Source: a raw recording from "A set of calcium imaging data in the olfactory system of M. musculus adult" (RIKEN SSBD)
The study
Two-photon GCaMP imaging in living adult mice of olfactory sensory neurons and of mitral/tufted cell dendrites in olfactory bulb glomeruli, under controlled nasal airflow and odor. Series vary airflow rate, odor, dilution, and periodic versus continuous airflow.

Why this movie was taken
It is one trial of many, not chosen for what it shows. It films the olfactory bulb, mitral/tufted cells (dendrites in glomeruli, inferred); GCaMP variant not recorded. Odor: acetophenone 1:100; airflow: periodic, one artificial sniff per 0.6 s (all inferred from file labels, the sniff period also from signals). Stimulus times are not recorded; onset near 54 s is inferred from sampled trials of the series, offset not given. Both panels show the same 509 x 24 µm strip, 0.66 µm per pixel, enlarged 3x. Top: fluorescence (gray, fixed contrast, gamma 0.8, lightly smoothed). Bottom: dF/F against the 47-52 s mean, 4 µm blur, detector offset not subtracted: black no change, red +30%, yellow +80%, white +150% or more, blue -25%, cyan -50%; the fixed scale can clip. 207 frames, 0.106 s apart, each the mean of 3 scans, cover 47.0-68.8 s of a 76 s recording. No motion or bleaching correction.

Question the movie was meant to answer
Does fluorescence along the strip change during the trial, where, when and in which direction, and does any change follow the sniff rhythm?

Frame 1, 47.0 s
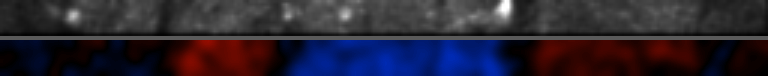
The strip crosses several glomeruli of a living mouse's olfactory bulb, the neuropil balls where olfactory sensory axons excite the apical dendrites of mitral and tufted cells. Sensory neurons expressing one receptor type generally converge on the same glomerulus, so each glomerulus acts as a separate input channel, and periglomerular and short-axon cells adjust its gain through inhibition. GCaMP, here probably in mitral/tufted dendrites, brightens when calcium enters during synaptic drive and spiking. The trial will deliver acetophenone on artificial sniffs every 0.6 s, asking which glomeruli are excited or suppressed and whether they follow the rhythm.

Before the inferred odor onset near 54 s, the dendrites are already active, and differently from one glomerulus to the next. One patch about 70 µm wide is modestly above its 47-52 s mean, the neighbouring stretch of about 150 µm is below its own, and tissue beyond that is slightly raised. These compartments are glomerulus-sized, or perhaps two glomeruli in the wide one, and each sits at a fairly even level, as expected if its dendrites share an input. They may be at different phases of sniff-driven activity, since sensory neurons can respond to airflow itself, but one frame cannot separate that from slow drift. The small bright spots in the fluorescence are possibly cell bodies or thick dendrites.

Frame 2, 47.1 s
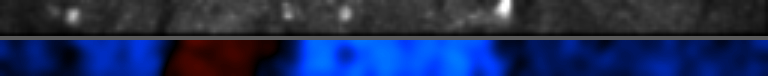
Calcium fluorescence falls along almost the whole strip within a tenth of a second, so this step is shared between glomeruli rather than belonging to one input channel. The raised 70 µm glomerular patch drops closer to its mean, the low 150 µm stretch sinks further, and the tissue on both outer sides goes from near or slightly above its mean to below it. The ranking between compartments largely survives, so a common fall is added to local differences that were already there.

The fall is not equal everywhere: the stretch and its flanking tissue lose about 15-17 percentage points, the 70 µm glomerulus only about 5. One reading is that dendrites in several glomeruli are clearing calcium after a sniff-driven rise, and the steps are small enough to belong to a decay lasting a few hundred milliseconds. A slight depth shift with breathing or pulse is less likely, because the bright spots beside the wide stretch keep their place and nearly all their brightness. A rebound repeating every 0.6 s would favour airflow-driven activity, though synchronized breathing could mimic it.

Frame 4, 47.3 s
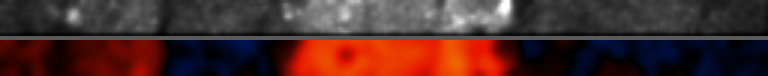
Dendrites in the 150 µm stretch take a strong, synchronous calcium load, swinging from well below their mean to roughly 35-45% above it, mostly within the last tenth of a second. This stretch was already recovering slightly while the outer tissue was still falling, so its drive probably starts earlier. The neighbouring tissue beyond the 70 µm patch then rises too, but less, while the far outer tissue dips and only returns near its mean. The 70 µm patch instead keeps falling to just below its mean, so it probably peaks at a different phase.

Such sharply bounded, opposite changes, with the bright spots staying in place, argue further against movement as the main cause here. A burst of receptor input, probably from airflow because odor is not expected yet, fits better; repetition must show whether it follows sniffs. One bright spot inside the active stretch changes proportionally less, so it may be a separate, less driven structure or simply have a brighter baseline.

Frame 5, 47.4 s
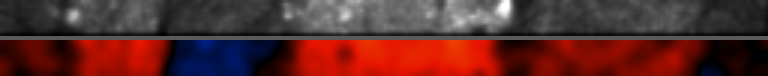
The sniff-like burst now recruits further glomerular territories, while the first to respond has stopped rising. Dendrites in the 150 µm stretch hold most of their calcium load but slip from nearly 40% to about 30% above their mean, so their input has probably passed its peak. A roughly 60 µm patch on the far side of the 70 µm glomerulus climbs to about 25%. On the opposite flank of the active stretch, about 125 µm of tissue goes from around its mean to about 15% above it within this tenth of a second, while the outermost tissue beyond it barely changes.

The 70 µm glomerulus still sinks, to about 8% below its mean, although both neighbours are high. It could be clearing calcium from an earlier peak, or be inhibited through periglomerular and short-axon cells; one cycle cannot tell. This staggered order suggests different response latencies in separate input channels, and further weakens whole-tissue movement as the explanation.

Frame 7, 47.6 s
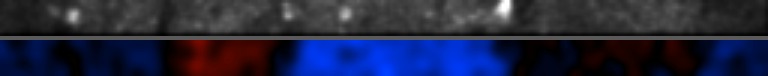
Dendrites in the 150 µm stretch unload calcium within about 0.2 s, falling from roughly 30% above their mean to around it and then about 20% below. The neighbours follow in their own order: the 60 µm patch stays raised a tenth of a second longer before slipping just below its mean, and the 125 µm flank is still near its peak as the stretch falls, then returns near its mean. The 70 µm glomerulus rises last, to about 10% above its mean, roughly half a cycle after the stretch.

This nearly restores the pattern of 0.6 s earlier, as expected from airflow-driven activity locked to the sniff, though one cycle is not proof. The mean includes the peaks, so a dip below it may be the trough between bursts rather than inhibition. The late glomerulus could have slow receptor input or rebound from inhibition.

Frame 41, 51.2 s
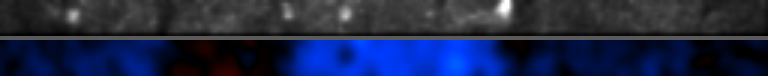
The glomeruli are still in their pre-odor rhythm, with no clear lasting shift in calcium level. Over the latest 0.6 s, dendrites in the 150 µm stretch rise from about 30% below their mean to nearly 40% above it, mostly within a tenth of a second, and are back at or below their mean 0.2-0.3 s later. The 60 µm patch rises with them but falls later, while the 125 µm flank peaks a tenth of a second after the stretch. The stretch has now burst six more times at 0.6 s spacing, each to about 36-41%, so the drive is regular and not a single event. Airflow acting on sensory neurons is the probable source, since air alone drives many glomeruli in rodents (PMC13116878), although synchronized breathing is not excluded.

The 70 µm glomerulus stays weak and variable: averaged over these cycles it swings by only about 5% either way and tends to peak 0.2-0.3 s after the stretch, so its late phase is a tendency rather than a fixed half-cycle offset. The outermost tissue, which barely moved in the first cycle, now clearly joins the rise, so recruitment probably varies between cycles.

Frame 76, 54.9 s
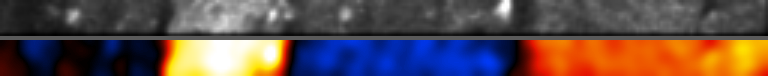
Acetophenone has probably reached the receptors: after the airflow rhythm runs unchanged to 54.2 s, the strip shows much larger, glomerulus-specific calcium responses, fitting the inferred onset near 54 s. The 70 µm glomerulus, weak and late on airflow alone, now leads. Its dendrites are about 45% above their mean while neighbours remain near or below theirs, then pass 150% within a tenth of a second. The 125 µm flank follows to roughly 120%, the outermost tissue exceeds 150%, and the margin at the strip's opposite end rises by about 65%. These probably receive odor-sensitive receptor input.

Half a second later the flank has fallen to about 45%, but the 70 µm glomerulus stays above 100%, suggesting longer input or slower calcium clearance. A small spot at its edge lights up about 0.2 s late, possibly a juxtaglomerular cell recruited locally.

The 150 µm stretch peaks at only about 25%, roughly two-thirds of its pre-odor burst, and its trough is shallower. Lateral inhibition or altered receptor input could compress its rhythm; one cycle cannot establish suppression. The 60 µm patch rises briefly to nearly 50%, about twice its airflow peak, and returns to baseline.

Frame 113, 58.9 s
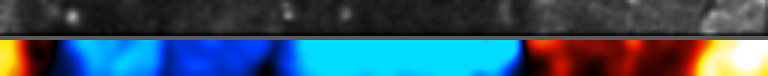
Acetophenone has now split the strip into glomeruli that keep following the sniffs and glomeruli held silent, a stronger separation than at onset. Dendrites in the 150 µm stretch have given no clear burst since the first odor sniff; their fluorescence passed -50% near 56 s and lies at about -57%, well below the pre-odor trough of about a third below the mean, with its sniff rhythm reduced to under 1%. Their baseline drive has therefore been lost, so this is suppression and not merely a compressed rhythm. The 60 µm patch is also nearly flat, just below -40%.

The 70 µm glomerulus, first to respond, declined through its mean near 57 s and now sits about 20% below it, so its excitation was transient; receptor adaptation or feedback inhibition could end it while other channels are still driven. The 125 µm flank still swings from about -20% to +45% each sniff, though its peaks have shrunk from about 120%. The outermost tissue cycles between about 40% and 150%, never emptying, and the strip's opposite margin pulses up to about 95%.

The spot at the stretch's edge has lost most of its brightness and one inside it is fading more slowly, while spots outside stay bright and in place. That argues against bleaching or movement and suggests these cells or dendrites are losing calcium too. Lateral inhibition through periglomerular and short-axon cells is a likely cause, but acetophenone suppressing the receptor input itself is also possible.

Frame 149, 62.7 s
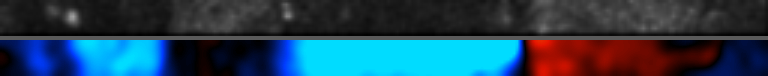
Excitation stops abruptly near 60.3 s while suppression outlasts it, so acetophenone was probably switched off about 6 s after it began. The 125 µm flank, the outermost tissue and the strip's opposite margin had burst on ten successive odor sniffs, but the eleventh burst, due near 60.5 s, is missing in all three. The flank then falls to about -34%, the opposite margin from peaks near 90% to about -12%, and the outermost tissue from about 150% to its mean. Gradual adaptation had already cut the flank's peaks to about 40%, but a stop on the same sniff in separate channels fits loss of odor better.

The flank's rhythm rebuilds over the next cycles, from peaks just below its mean to about +20%, so the airflow probably continues. If the sniff stays at 0.6 s, the flank now peaks about half a cycle from its pre-odor phase, while the outermost tissue, swinging weakly between about -5% and +15% some 0.2 s after it, keeps its phase. The flank's drive or inhibition has therefore probably changed its timing.

The 150 µm stretch stays near -60% without a detectable sniff rhythm, and the 60 µm patch near -45%, so silence does not need continuing excitation. The bright spots inside the stretch and at its edge have nearly faded away, while spots outside it stay bright.

The 70 µm glomerulus bottoms near -33%, then shows small bumps about every 0.6 s that grow from about 61.4 s; the latest returns to its mean within 0.2 s, rising before the flank. This looks like graded recovery and not irregular firing.

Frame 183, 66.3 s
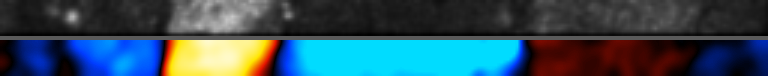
The 70 µm glomerulus has regained much of the strong excitation it lost after odor onset, now as sniff-locked bursts that grow on every cycle. Its peaks climb from about 15% at 63.2 s through 50%, 70%, 85% and 105% to about 120%, far beyond the 5% or so typical of airflow alone, and it empties to just below its mean between them. This graded growth continues the small bumps seen before 62.7 s.

Acetophenone may be washing out. In other work, many mitral/tufted glomeruli rise and then fall as concentration increases, explained by lateral inhibition and most often seen with high-affinity receptors (PMC11908152); such a channel would fire again as the level drops back through an effective range. Release from inhibition or recovery from adaptation could also contribute, and the concentration is not measured here.

The 150 µm stretch stays near -60% with no detectable sniff rhythm, so release is not general. The 60 µm patch eases to between -20% and -30% at its peaks. Its rhythm is similar across its whole width, and the suppressed stretch on the other side of the bright glomerulus shows none, so this is probably real recovery and not scattered light. The 125 µm flank still cycles weakly, about -25% to +20%, with the outermost tissue peaking about 0.2-0.3 s after it.

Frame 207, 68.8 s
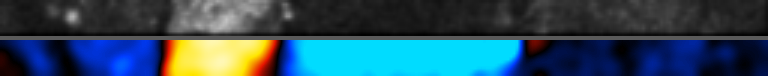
The reawakened 70 µm glomerulus is still strengthening slightly, with no sign yet of a return to its quiet pre-odor state. Its latest dendritic bursts reach about 130%, fall to below 10% within about 0.4 s, then climb through 90% to about 140% within 0.2 s. Drive effective enough to excite it thus recurs on every sniff, and washout through a favourable concentration remains only a guess until the bursts shrink.

The 125 µm flank peaks nearly with it, but its peaks have shrunk from about +20% to its mean as the 70 µm bursts grew, with troughs near -25%, so it has not simply recovered. Inhibition from the strengthening neighbour is one possibility, slow loss of its own input another. The outermost tissue peaks at about +20% some 0.2-0.3 s after the flank, almost in antiphase. If the sniff stays at 0.6 s, the outermost tissue has kept its pre-odor phase and the flank has moved, which does not point to slower input in the outer tissue.

The 150 µm stretch stays near -60% without a sniff rhythm. The 60 µm patch eases to about -20% at its peaks, probably a real partial recovery, at a phase about half a cycle from its pre-odor one. The trial has thus reassigned the sniff rhythm between glomeruli, not just scaled it, with acetophenone the probable cause.

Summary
Glomeruli collect receptor-specific input, and mitral/tufted dendrites read it out under local inhibition. From 47 to 54.2 s, probably on airflow alone, the 150 µm stretch bursts every 0.6 s, from about a third below its mean to 35-40% above, while its neighbours join with different delays and the 70 µm glomerulus barely responds.

From about 54.3 s, probably as acetophenone arrives, the 70 µm glomerulus exceeds +150%. Its calcium then declines over about 3 s with little sniff modulation, and lies mostly below its mean from about 57 to 63 s. The flank, the outermost tissue and the strip's opposite margin burst on ten successive sniffs, then stop together near 60.3 s, probably because the odor ends. The 150 µm stretch gives its last clear burst at 54.4 s, passes -50% near 56 s and stays near -60% to the end, more than 8 s after the probable offset; the 60 µm patch is suppressed but partly recovers late. From about 61.4 s the 70 µm glomerulus recovers in growing sniff-locked bursts, reaching about 140% at 68.7 s. Lateral inhibition, receptor-level suppression, adaptation and washout are candidate causes, not demonstrated ones.

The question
Yes: fluorescence changes, in both directions and by glomerulus. The movie answers this clearly for place, direction and timing. The 47.0-51.2 s frames show the baseline rhythm, 54.3-54.9 s the excitation, 58.9 and 62.7 s the suppression, 60.3 s the shared stop of excitation, and 63-68.8 s the renewed bursts.

Sniff following is answered in large part. A 0.6 s rhythm is present in every region before odor, persists in the flank and outermost tissue during it, disappears from the 150 µm stretch, and returns in the 70 µm glomerulus and the 60 µm patch. The fluorescence shows no rhythm hidden under the -50% clip: the stretch's swing falls from about a third of its mean to about 0.1%. But the sniff period was itself partly inferred from these signals, and synchronized breathing is not excluded. Without recorded stimulus times, a blank trial or repeats, odor causation and offset remain inferred.

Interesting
The 70 µm glomerulus goes from sustained excitation to silence to sniff-locked bursts, and the bursts begin only after the probable offset. Strong odor may drive its receptor neurons into depolarization block, or inhibition may override a saturated high-affinity input, as proposed for non-monotonic mitral/tufted glomeruli (PMC11908152); either would reverse as concentration falls. Post-odor activity unlike the odor response is also known in mitral/tufted dendrites (PMC13066794). I am confident of the sequence, less of the cause. Imaging receptor terminals across dilutions, with a recorded odor concentration, would test it.

The 150 µm stretch falls below its airflow-only trough and outlasts all neighbouring odor bursts, so ongoing activity is probably lost as well as bursts. The bright spots inside it and at its edge fade with it while spots outside do not, so they may belong to this unit, and bleaching is unlikely. Suppression is near certain, its source unknown. Blocking GABA receptors while imaging receptor terminals would separate inhibition from lost input.

After the probable offset the flank and the 60 µm patch follow the sniff about half a cycle from their pre-odor phase, while the outermost tissue keeps its own. The late 0.2-0.3 s gap between flank and outermost tissue therefore comes from the flank's shift. I am moderately sure, because it assumes a steady 0.6 s sniff. Recording the airflow would test it, and changing the sniff period would distinguish fixed latency from fixed phase.

